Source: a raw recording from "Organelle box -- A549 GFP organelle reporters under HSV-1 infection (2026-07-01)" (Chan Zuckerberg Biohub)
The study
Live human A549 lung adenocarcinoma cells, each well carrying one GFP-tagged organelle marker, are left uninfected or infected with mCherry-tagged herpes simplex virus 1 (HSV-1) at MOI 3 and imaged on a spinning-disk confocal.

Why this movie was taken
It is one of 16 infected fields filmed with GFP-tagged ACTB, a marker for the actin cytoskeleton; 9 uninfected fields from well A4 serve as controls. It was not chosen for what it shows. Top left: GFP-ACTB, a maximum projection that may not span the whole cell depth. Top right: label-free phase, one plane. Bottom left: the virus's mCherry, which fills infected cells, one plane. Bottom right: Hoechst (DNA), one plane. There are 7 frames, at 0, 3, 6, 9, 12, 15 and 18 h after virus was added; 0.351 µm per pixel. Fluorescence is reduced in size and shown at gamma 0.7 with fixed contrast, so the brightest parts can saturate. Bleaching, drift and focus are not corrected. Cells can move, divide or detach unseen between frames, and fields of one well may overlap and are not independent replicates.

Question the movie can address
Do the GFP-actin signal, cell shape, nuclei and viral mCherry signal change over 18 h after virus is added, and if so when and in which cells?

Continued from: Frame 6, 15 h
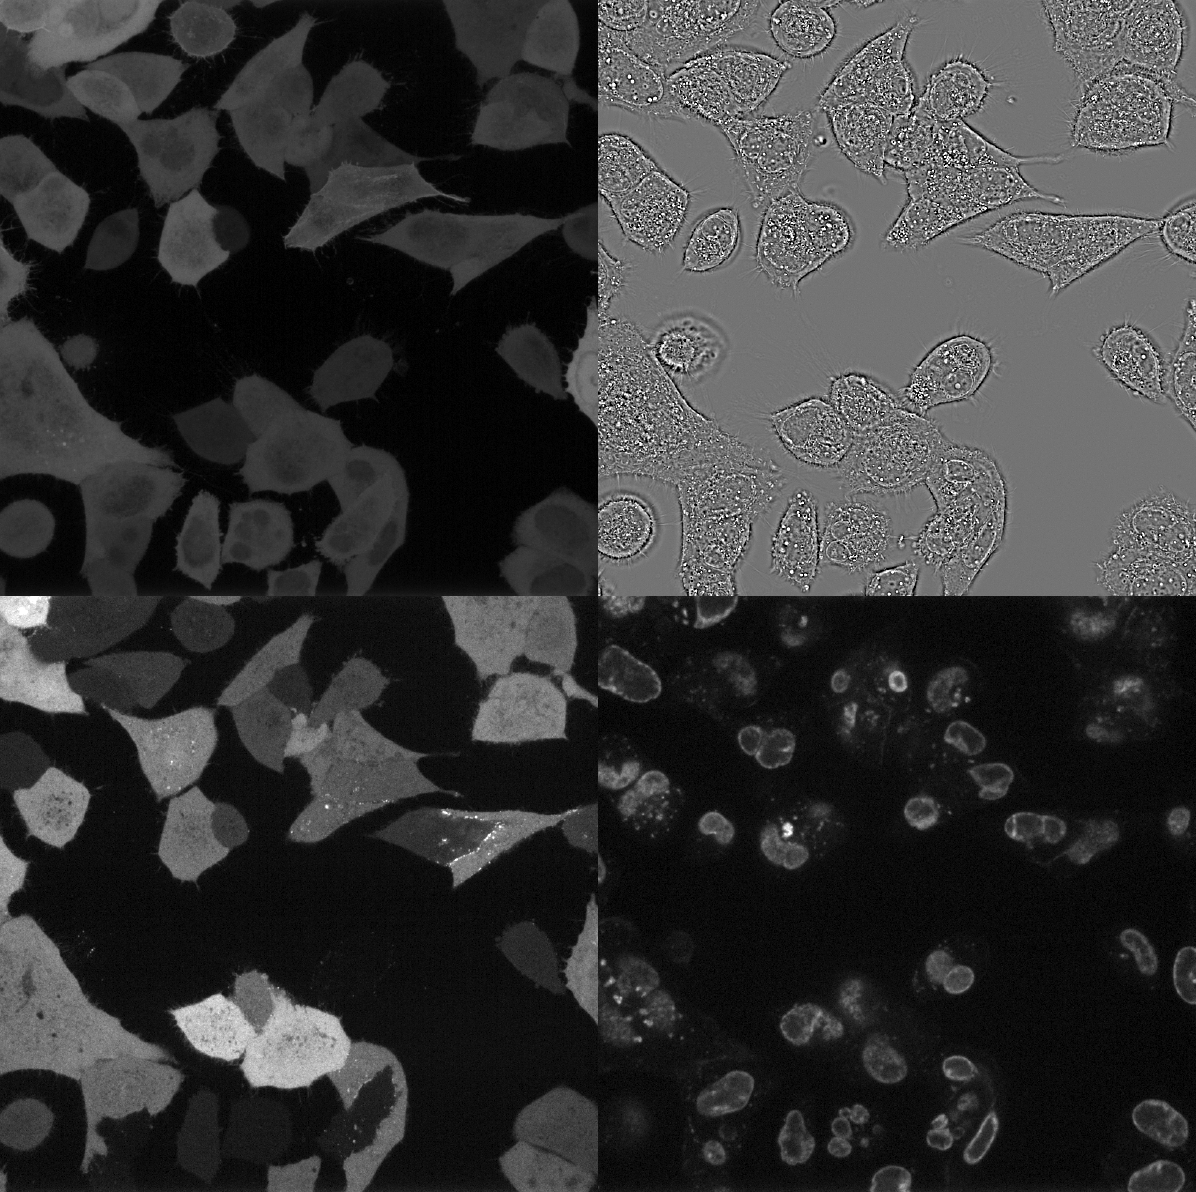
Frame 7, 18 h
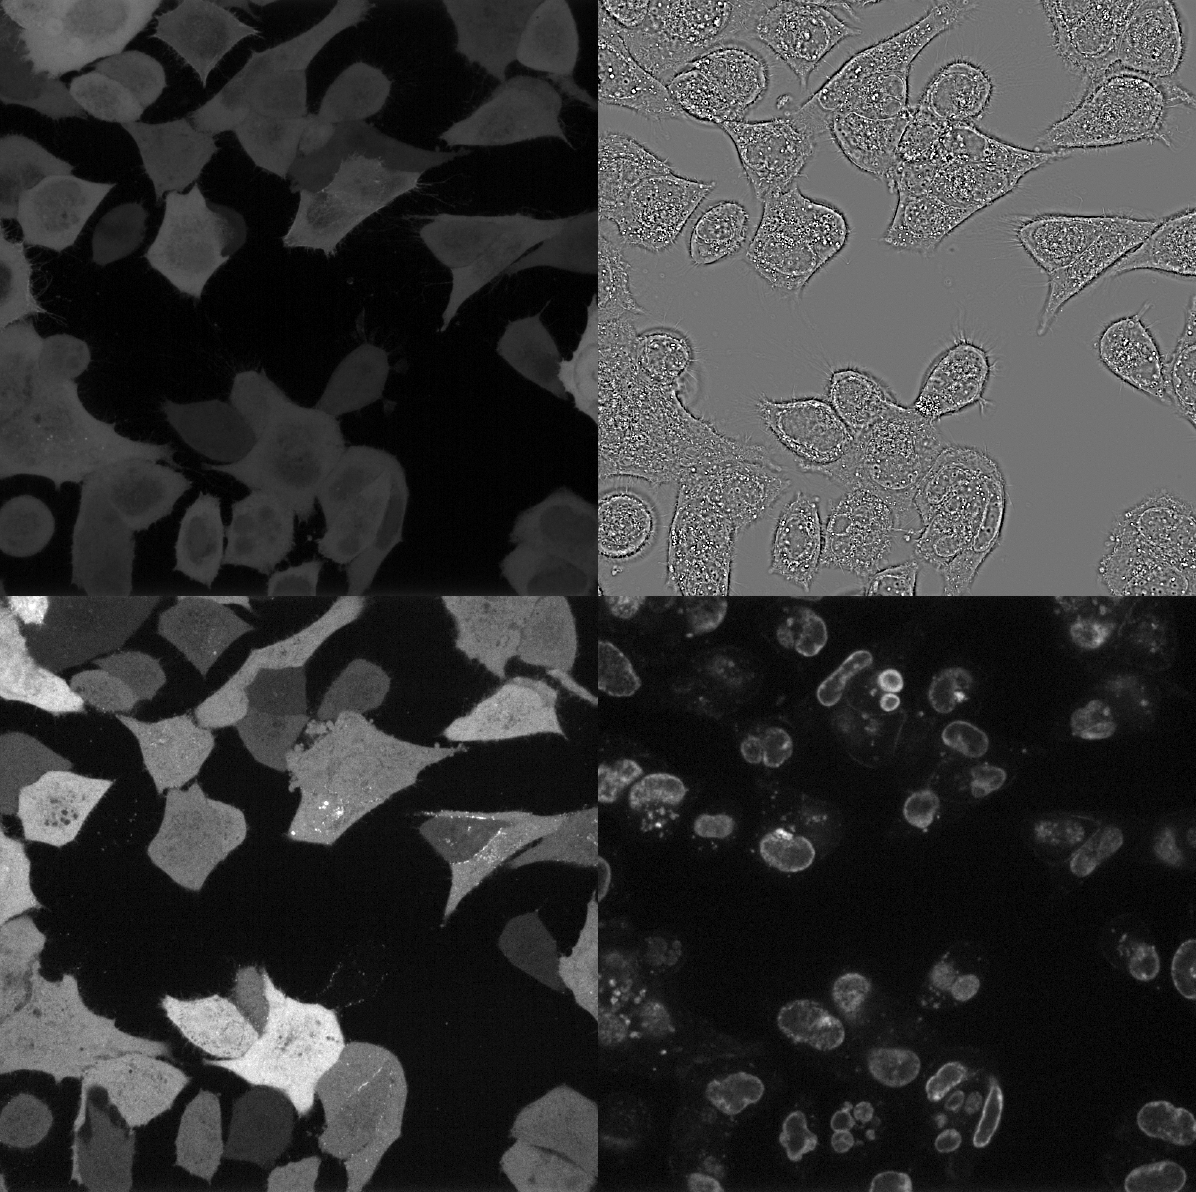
Viral expression is still spreading, and mCherry levels are evening out in some touching cells while other neighbours keep sharp differences. In the lower cluster, the dark cell wrapped by a brighter one at 15 h has risen about fivefold to match it, with a fine punctate line crossing the shared area. The small dim cell against the large central one has also caught up. Fusion could mix mCherry this fast, but GFP-actin still differs across both pairs, so incomplete mixing, overlap or late expression remain possible.

Most infected cells are remodelling rather than detaching. A rounded upper cell has spread to sharp corners. The bundle-crossed cell keeps some edge filaments, weaker than at 12 h but little changed since 15 h; in infected N2A cells HSV-1 dismantles stress fibres by 24 h, dependent on its US3 kinase (PMC13431605). A beaded mCherry margin has appeared on its GFP-dim neighbour, and similar beads replace the mCherry of a small bright cell above, whose GFP-actin outline persists. That cell may have leaked, fused or left the focal plane. Rimmed nuclei persist.

Two oval cells have almost no cytoplasmic mCherry: one sits near background and the other barely above it. Puncta outline the latter and dot the former, possibly shed virions or vesicles on their surfaces. The ragged cell above the left syncytium is larger and intact again.

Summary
A549 cells stay flat by balancing actin-driven spreading, cortical contraction and adhesion. HSV-1 must cross the actin cortex and deliver its genome to the nucleus, after which viral gene expression makes mCherry. At 0 h the cells formed spread islands with diffuse GFP-actin and ruffled free edges. By 3 h some were contracting, and by 6 h contacts had opened, several cells had rounded and retraction fibres were visible, yet only a few cells had faint mCherry. By 9 h many cells expressed mCherry at very different levels, and the sheet had become small clusters and isolated cells. From 12 to 18 h expression rose and spread to nearly all cells, while many infected cells flattened again. Uninfected fields instead spread until they covered 91–100% of the view. GFP-actin filaments stood out in one retraction-fibred pair at 9 h, crossed a spread cell there at 12 h and had weakened by 15 h. Nuclei with bright Hoechst rims, suggested from 9 h and clear by 15 h, fit host chromatin displaced by viral replication compartments (PMC6832731). Some cells probably fused, but widespread death was not seen.

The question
Yes, with limits. Viral mCherry is absent at 0 and 3 h and marks about 2% of the cell area at 6 h, 40% at 9 h, 79% at 12 h and 96% at 18 h. Shape changes earlier: local contraction at 3 h, rounding at 6–9 h and partial re-spreading at 12–18 h. Cell cover falls from 80% to 51% by 9 h and reaches 55% at 18 h. Two other infected fields also lost cover by 9 h, while three uninfected fields gained it throughout, so contraction goes with the infected well even though it does not track mCherry cell by cell. Mean GFP-actin over the cell area falls 41% in 18 h, against 7–15% in controls, more than control bleaching accounts for; rounding should brighten rather than dim a projection. Reporter loss, reduced synthesis or focus could explain it, and total actin was not measured. Nuclei are deformed by 6 h, and by 18 h rims are stronger than in controls (median rim-to-interior Hoechst 1.2–1.3 against 1.0–1.1), though focus and pre-existing lobed nuclei limit counting. Fields from one well of each kind are not independent replicates.

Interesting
1. Two oval cells had almost no cytoplasmic mCherry at 18 h and stayed compact from 9 h, while many expressing cells re-spread. Since uninfected wells did not contract, a signal before detectable expression, or one from infected neighbours, may drive rounding. Confidence is low with two cells. Tracking shape against mCherry onset, with UV-inactivated virus and conditioned medium on fresh cells, would separate entry, expression and neighbour effects.

2. The left-edge body at 9 h is the strongest fusion candidate: neighbours differing more than threefold in GFP-actin at 6 h became one area with similar GFP-actin and mCherry throughout, several nuclei and no internal borders. The lower-cluster crescent is a second, and it stayed continuous at 15 h. Elsewhere, touching cells matched in mCherry by 18 h while GFP-actin still differed, so partial fusion, overlap or late expression remain open. Mixing differently labelled cells, or using virus lacking gB, with z-stacks every few minutes, would test it.

3. Bright mCherry puncta lined the right-hand pair's contact at 15 and 18 h. The pattern is clear, its identity is not: virions, vesicles or aggregates are possible. Staining for capsid, glycoprotein and junction proteins, then electron microscopy, would distinguish these.

